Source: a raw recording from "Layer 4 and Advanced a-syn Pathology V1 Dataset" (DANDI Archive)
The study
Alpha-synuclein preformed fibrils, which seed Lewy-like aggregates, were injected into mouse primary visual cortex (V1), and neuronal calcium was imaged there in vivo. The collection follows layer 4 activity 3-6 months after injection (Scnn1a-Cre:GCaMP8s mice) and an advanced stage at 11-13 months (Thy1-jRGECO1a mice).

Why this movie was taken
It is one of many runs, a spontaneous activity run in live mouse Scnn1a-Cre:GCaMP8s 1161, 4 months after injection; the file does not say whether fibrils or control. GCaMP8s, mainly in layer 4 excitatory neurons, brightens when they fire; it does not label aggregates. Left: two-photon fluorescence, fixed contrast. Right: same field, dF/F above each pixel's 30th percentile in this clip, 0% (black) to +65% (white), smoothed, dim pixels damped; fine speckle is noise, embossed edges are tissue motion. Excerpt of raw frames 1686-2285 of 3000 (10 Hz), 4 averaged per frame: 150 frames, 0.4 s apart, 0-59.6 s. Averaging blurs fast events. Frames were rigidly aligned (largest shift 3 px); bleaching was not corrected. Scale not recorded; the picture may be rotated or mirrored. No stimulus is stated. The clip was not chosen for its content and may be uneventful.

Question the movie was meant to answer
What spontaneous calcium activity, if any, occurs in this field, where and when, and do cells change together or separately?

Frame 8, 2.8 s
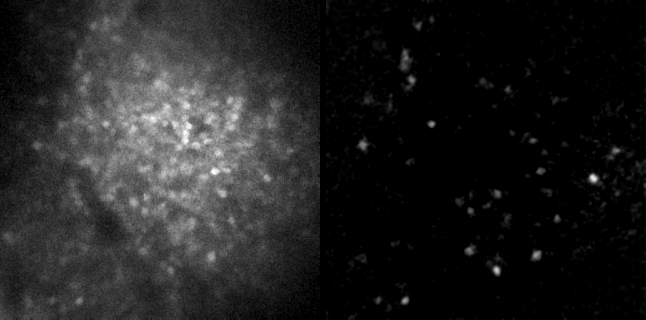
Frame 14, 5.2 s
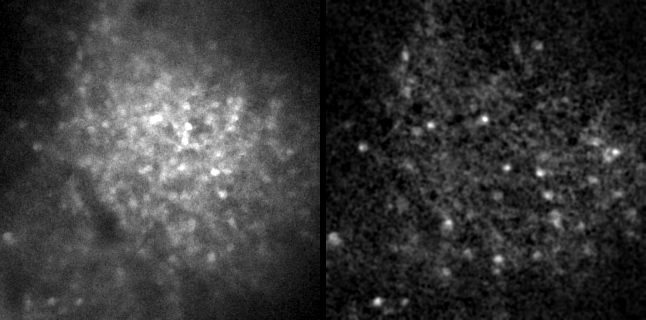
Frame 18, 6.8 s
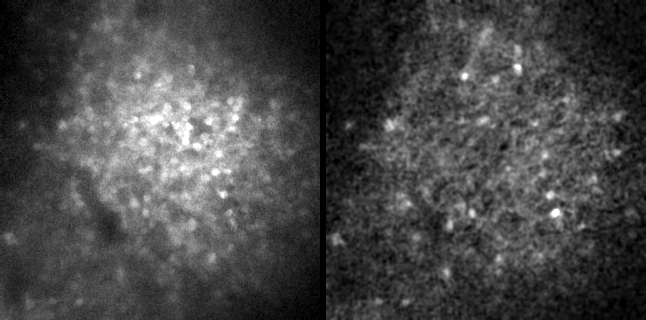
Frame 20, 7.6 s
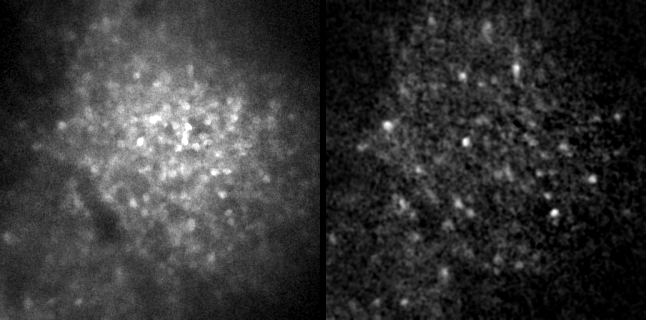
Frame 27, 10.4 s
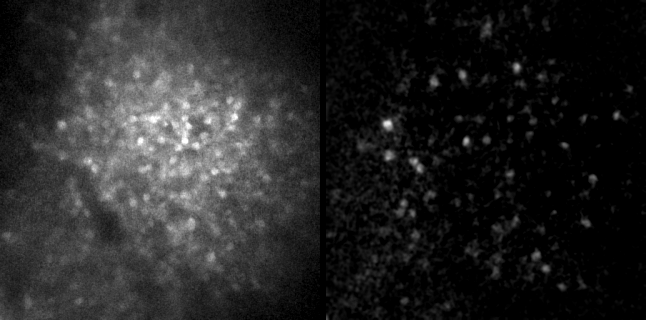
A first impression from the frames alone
The late upper-patch trio may be a recurring ensemble: at least two members seem to have lit together at about 1.6 s. In the close-ups, two of the cell-sized spots inside the diffuse group at 1.6 s sit at nearly the same positions as two trio cells at 56.0–56.4 s. Faint spots near two trio positions also stand out in the low at 47.2–47.6 s. The notes treat the 0.8–1.6 s group and the trio as separate events. If they are the same cells, a small local set was recruited repeatedly across almost a minute, strongly only at the end, which fits recurrently coupled or commonly driven layer 4 neurons. The positional match was judged by eye; a shared ensemble is inference.

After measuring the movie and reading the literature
Two neurons light again; trio not proven
Of three neighbouring brain cells that flared together near the end of a one-minute clip, two had also brightened together at the start, but when the slow changes shared with many other cells are allowed for, the three do not coincide more than chance, so a fixed team of cells is not shown.

Three neighbouring layer 4 cells flare together near 56 s. The first reader suspected that at least two had lit together at 1.6 s, making the trio a recurring ensemble. The first half holds for two of three cells; the second is not shown.

The test that matters came out against the trio. Frames before the flare with all three raised exceed full circular shifts (7 against 0.8, p = 0.012-0.014). When traces are shifted by only 2-6 s, so that slow changes stay in place, the excess is 4 frames against 1.4 (p = 0.11, and 0.09-0.25 at thresholds 4-12). Recordings of all 3000 frames, a z-stack and the same field in another run were not available.

What is seen. A and B are bright at 1.6-2.0 s, 7 to 9 noise units above neuropil, within 0.5 px of their late positions and with matching footprints. C is silent then, and a different neighbour is active. The spots at 47.2-47.6 s are leftovers of a plateau seen during a whole-field dip. At 46.4 s all three are raised, but C shows no distinct rise. A-B rises coincide three times (p = 0.053), twice before the flare (p = 0.073). Their overlap beats all 22 short shifts at one threshold, but not at a lower one (18%).

Why they look coupled. About a fifth of 188 cells are raised at 0-8 s and again at about 40-57 s, and a fifth do the opposite. The trio follows this mode, and removing it halves the A-B correlation and leaves little for C. A neighbour outside the trio correlates with B and C just as well. Of 1482 other triples chosen for late activity, 81 share as many earlier frames. Against my reading, the trio is unusually tight within the slow mode: only 6 of those 1482 triples, and 0.3% of 754 local ones, match its correlation. A pair-specific link therefore remains possible.

What is inferred. Membership in a slow network state or common input is the likeliest reason; its cause is untested. A focus change that returned could mimic it; vessel contrast, sharpness and lateral shift give it no support, but they are weak tests.

Repetition. The trio could be tested in none of five other movies. Fast local triples occur in three of five, but the screen missed a cell visible here.

Context. No source paper was found. Recurring ensembles with changing members are established in layer 2/3 of mouse visual cortex. Injection status is unknown, so nothing is attributed to synuclein.

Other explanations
1. Specific recurrent or commonly driven local group, most plausibly only the pair A-B. For: 3 A-B coincidences v 0.67 expected (p = 0.053; 2 pre-flare, p = 0.073); 0 of 22 short shifts reach A-B overlap at threshold 8; A, B and D high-passed over the whole clip exceed all 754 local triples, but that includes the flare used to choose them. After removing 10 components A-C is 0.37-0.41. Against: threshold-dependent (18% at threshold 6); membership changes each time; trio fails the short-shift test. About 15%.
2. Slow axial focus drift that leaves and returns. For: PC1 is bidirectional; early-mid and late-mid maps correlate 0.46 with separate baselines. Against: PC1 unrelated to lateral shift (0.04, 0.07) and vessel contrast (-0.08), sharpness shows no matching change; the 1.6 and 56 s events are faster. These are weak tests without a z-stack. About 14%.
3. Neuropil or out-of-focus spill. A glow surrounds both events, but A and B keep compact footprints after annulus subtraction and neighbours (194,92), (169,79), (175,99) do not follow the flare. About 3%.
4. Chance re-lighting of two independent cells, or cells at different depths. Field-wide overlap is at chance (5 v 4.0 expected), so a single early pairing is weak evidence by itself. About 3% as sole cause, given the slow correlation.

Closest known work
Nearest: PMC8376248 (opened at passages): spontaneous and evoked ensembles in awake mouse visual cortex, layer 2/3, tested with circular-shift surrogates over 5-min sessions; some ensembles recur within and across sessions with partly changing membership. Same: recurring coactive groups and the same null. Differs: layer 2/3, GCaMP6, three merged planes, long sessions. What would be left as new is only the layer 4 setting, and here the trio is not established.
PMC8643497 (opened at passages): fibril-seeded mice, layer 2/3 somatosensory cortex; more spontaneous activity, pairwise correlation raised during whisking, not in stationary epochs. Different area, layer and injection site; no tracked local trio in the passages read.
PMC7318612 (opened at passages): axial motion substantially changes apparent activity-running correlations; basis for rival 2.
PMC10774145 (abstract only): ensemble stimulation in mouse visual cortex activates closer similarly tuned cells and suppresses cells beyond 30 um; no scale here to compare.

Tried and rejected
47.2-47.6 s spots as an event: rejected. C at 1.6 s: absent in both panels. Trio excess by full circular shift (14 frames v 1.8, p = 0.003 with the flare; 7 v 0.8 without): real, but not kept as evidence of a unit, because it ignores the slow state, the flare chose the trio, and the short-shift test fails. Lateral drift and repeated frames: rejected. Left-panel clipping: A, B, D at most 0.3%, C 9%, so C was rechecked in the right panel; the C rise tests in a check remain affected. Same cells in other runs: registration failed. Automatic triple screen: misses D.
Processing: averaging 4 frames (0.4 s) can make sequential firing look simultaneous, so synchrony is only known to about 0.4 s. The 60 s excerpt leaves few events and starts close to the first one. The 30th-percentile baseline comes from the clip, so slow plateaus read as raised dF/F, and a whole-field dip isolates residual spots, as at 47.2 s. A single plane cannot separate depth. Rigid alignment and smoothing cannot by themselves create the compact A and B spots.

